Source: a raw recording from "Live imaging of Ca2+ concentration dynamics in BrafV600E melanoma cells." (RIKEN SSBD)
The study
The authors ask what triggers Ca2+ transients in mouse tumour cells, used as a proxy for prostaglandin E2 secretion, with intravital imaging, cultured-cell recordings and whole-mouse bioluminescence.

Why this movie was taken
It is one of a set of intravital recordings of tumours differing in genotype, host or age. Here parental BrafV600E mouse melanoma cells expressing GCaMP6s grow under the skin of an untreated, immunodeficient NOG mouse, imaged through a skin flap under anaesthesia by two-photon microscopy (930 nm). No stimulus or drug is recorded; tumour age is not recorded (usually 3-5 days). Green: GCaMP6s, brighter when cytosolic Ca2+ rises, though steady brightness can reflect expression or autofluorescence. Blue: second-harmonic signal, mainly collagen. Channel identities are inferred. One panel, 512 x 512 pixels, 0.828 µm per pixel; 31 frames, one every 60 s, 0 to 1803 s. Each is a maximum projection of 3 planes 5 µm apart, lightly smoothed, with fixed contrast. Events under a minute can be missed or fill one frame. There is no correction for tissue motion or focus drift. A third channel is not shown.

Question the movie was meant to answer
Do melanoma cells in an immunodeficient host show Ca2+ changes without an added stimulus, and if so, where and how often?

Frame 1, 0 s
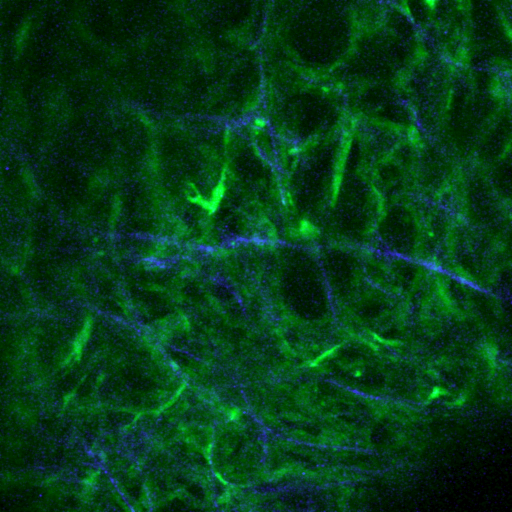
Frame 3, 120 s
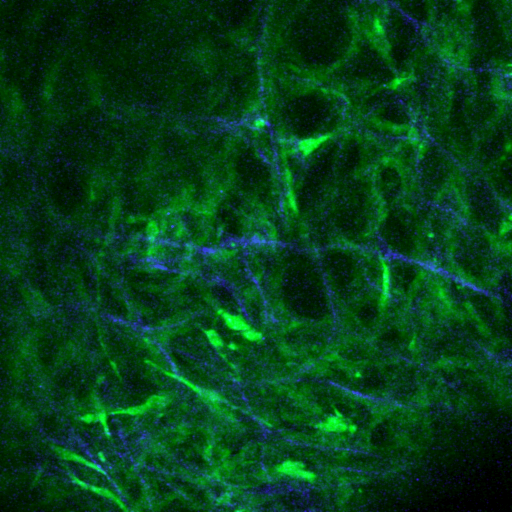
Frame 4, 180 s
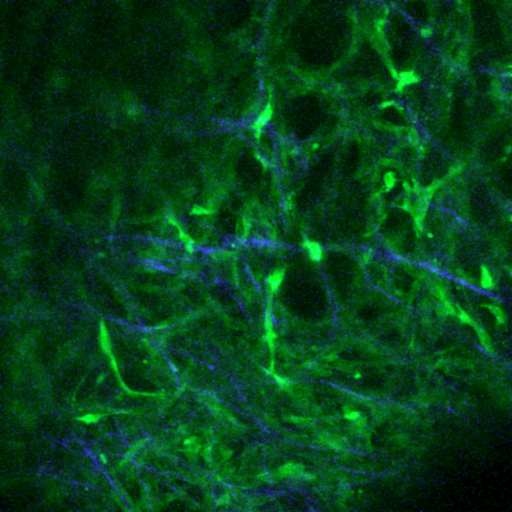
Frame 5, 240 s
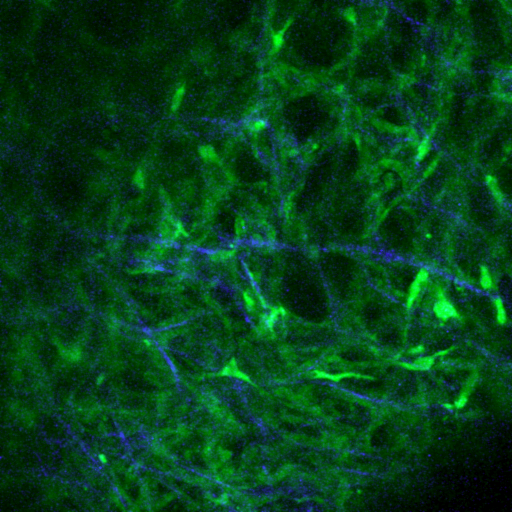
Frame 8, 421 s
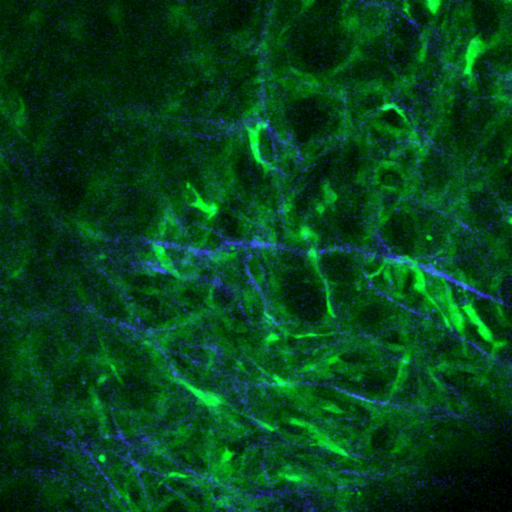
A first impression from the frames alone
Two neighbouring melanoma cells fire in a fixed order, one minute apart, and their cycles lengthen together. Seen: the tailed cell is high at 0, 300, 601, 1202 and 1623 s, and the spindle beside it is high at 60, 361, 661, 1262 and 1683 s. At 962 s the spindle also fires, one minute after only a weakly lit process is visible at the tailed cell's site (902 s). The last gap stretches to seven minutes in both cells. Inference: a shared period could arise by chance in two regular cells, but a common change of period with the lag preserved suggests a directed link (ATP, gap junction, contact or strain) or a common pacemaker. A delay of up to a minute is slow for ordinary gap-junction Ca2+ spread between touching cells, so slow diffusible relay or recovery-limited entrainment is worth considering. The notes found no excess co-firing of neighbours in the same frame across the field; a same-frame test would miss lagged links.

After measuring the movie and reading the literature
Two neighbouring melanoma cells flash in fixed sequence
In a living mouse tumour, one melanoma cell lit up with calcium one frame before a cell about 38 micrometres away in five clear cycles and one weak one, but it is a single pair in one movie, so chance between two regular cells is not ruled out.

Melanoma cells in this immunodeficient host flash with Ca2+ again and again, most often about every five minutes. The first reader singled out two cells above the collagen strand and proposed that one follows the other by a minute and that both slow together.

The order is there, in one pair in one movie. After registration the tailed cell is bright at frames 1, 6, 11, 21 and 28 and the spindle at 2, 7, 12, 17, 22 and 29. The missing leader event, frame 16, is faint but on the tailed cell's own process. So five of six spindle events have a clear leader one frame before, and the sixth a weak one. 'Lengthening together' rests on one final seven-frame interval in each cell.

The cause is untested: nothing here perturbs either cell. The statistics are mixed. Against chance: under one detection rule for all cells, this is the only pair so well matched (1 of 61 near, 0 of 1,709 farther pairs), and simulated independent cells give such a near pair in 2.5-6% of fields at four settings; at three others the figure is 14-31%. Adding frame 16 by hand gives 0.3%, but that choice was made after seeing the pattern. For chance: neighbours show no general lagged excess (0.300 near, 0.312 all), and keeping the cells' own intervals makes a perfect match appear in 12% of fields. The field test would detect four links among 61 pairs but usually miss one (17% power). It therefore argues against common links, not this one.

A third cell lying between the two follows its own rhythm at 1, 8, 14 and 22, which argues against, but does not exclude, a diffusible signal. Late slowing may be partly shared by the field (6.3 to 7.2 frames), though p=0.11 within cells.

No replicate could test it: the other two 60-s movies contain no near pair with both cells firing five times. In 6-s movies transients last about 36 s, so 60-s frames can miss events and the true delay lies anywhere from near zero to about two minutes. Maximum projection hides depth and contact.

My judgement is chance phasing of two regular cells about 60%, directed link 20%, shared driver 15%, artefact 5%. The nearest account I opened is the lab's review, in which endothelial TXA2 acts through Gq; only the repeated pair order would be new. The likely source paper was not available. Seconds-scale imaging with leader ablation would decide.

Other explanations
1. Directed link, tailed cell to spindle, by a slow signal or strain (about 20%). For: order kept in 5 clear plus 1 weak cycle and through the 7-frame gap; the reverse order would need lags 4,4,4,4,6 frames; rarity at standard settings. Against: no general near excess; a cell between them on its own rhythm; astrocyte ATP waves at about 9 µm/s would cross 38 µm in about 4 s (inference from another cell type).
2. Shared external driver with different latency, e.g. endothelial TXA2, which the lab reports as the main Gq ligand in this model (review) (about 15%). Against: the cell between does not follow. Vessels are not visible, so it is untested.
3. Artefact making the pairing (about 5%): 60-s sampling of transients with median FWHM about 36 s, or overlap in the projection. One cell split in two is unlikely: masks are separate and not strongly co-lit.

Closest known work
Nearest: PMC9903460 (opened, passages), same lab and same GCaMP6s melanoma; transients need Gq and are driven by endothelial TXA2. Left as new: only the repeated one-frame order in one pair.
PMC10945702 (opened, passages): a Ca2+ transient in one MDCK cell causes PGE2-mediated PKA activation around it; the authors did not see that spread in melanoma. Same: paracrine signal after Ca2+. Differs: PKA readout, no delayed Ca2+ transient.
PMC5640625 (opened, passages): astrocyte Ca2+ waves by gap junctions (about 23 µm/s) and ATP (about 9 µm/s). Differs: seconds, in vitro, mechanically evoked.
PMC5317010 (not opened; search abstract): intercellular Ca2+ spikes and waves in Drosophila discs.
From memory, not tested: pacemaker-like glioblastoma cells; two searches did not return that work.

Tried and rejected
- Drift: registered; events persist at fixed positions. Focus: the local background median stays 70-83 and the static pattern correlates 0.75-0.96 with the median map throughout, so focus flicker does not explain the alternation.
- Projection: 3 planes 5 µm apart are maximum-projected, so the cells may lie at different depths, contact cannot be judged, and light from overlapping cells enters the masks (spindle frames 11, 13, 26, 31). Projection alone would not create a repeating one-frame order. Smoothing is small (0.8 px). 60-s sampling can drop events and hides the true lag (anything from near 0 to about 2 min).
- Single-pair circular shifts: 4 of 31 match as well, so weak for periodic trains. Own-interval shuffles of this pair alone: 15% reach 6/6 at any tested lag, 5% at the observed lag.
- Near-pair means at loose settings fall below surrogates (e.g. 0.284 against 0.291-0.345); there is no excess either way worth interpreting, since masks then mix cells.
- N1 near 0.40 vs far 0.317 (8 near pairs) and KO 0.301 vs 0.332 (13) are too few.
- First-pass detection in 6-s movies was mostly single-frame noise; replaced by a check. Same-frame dedupe can delete real co-firing neighbours, so lag 0 was not interpreted.

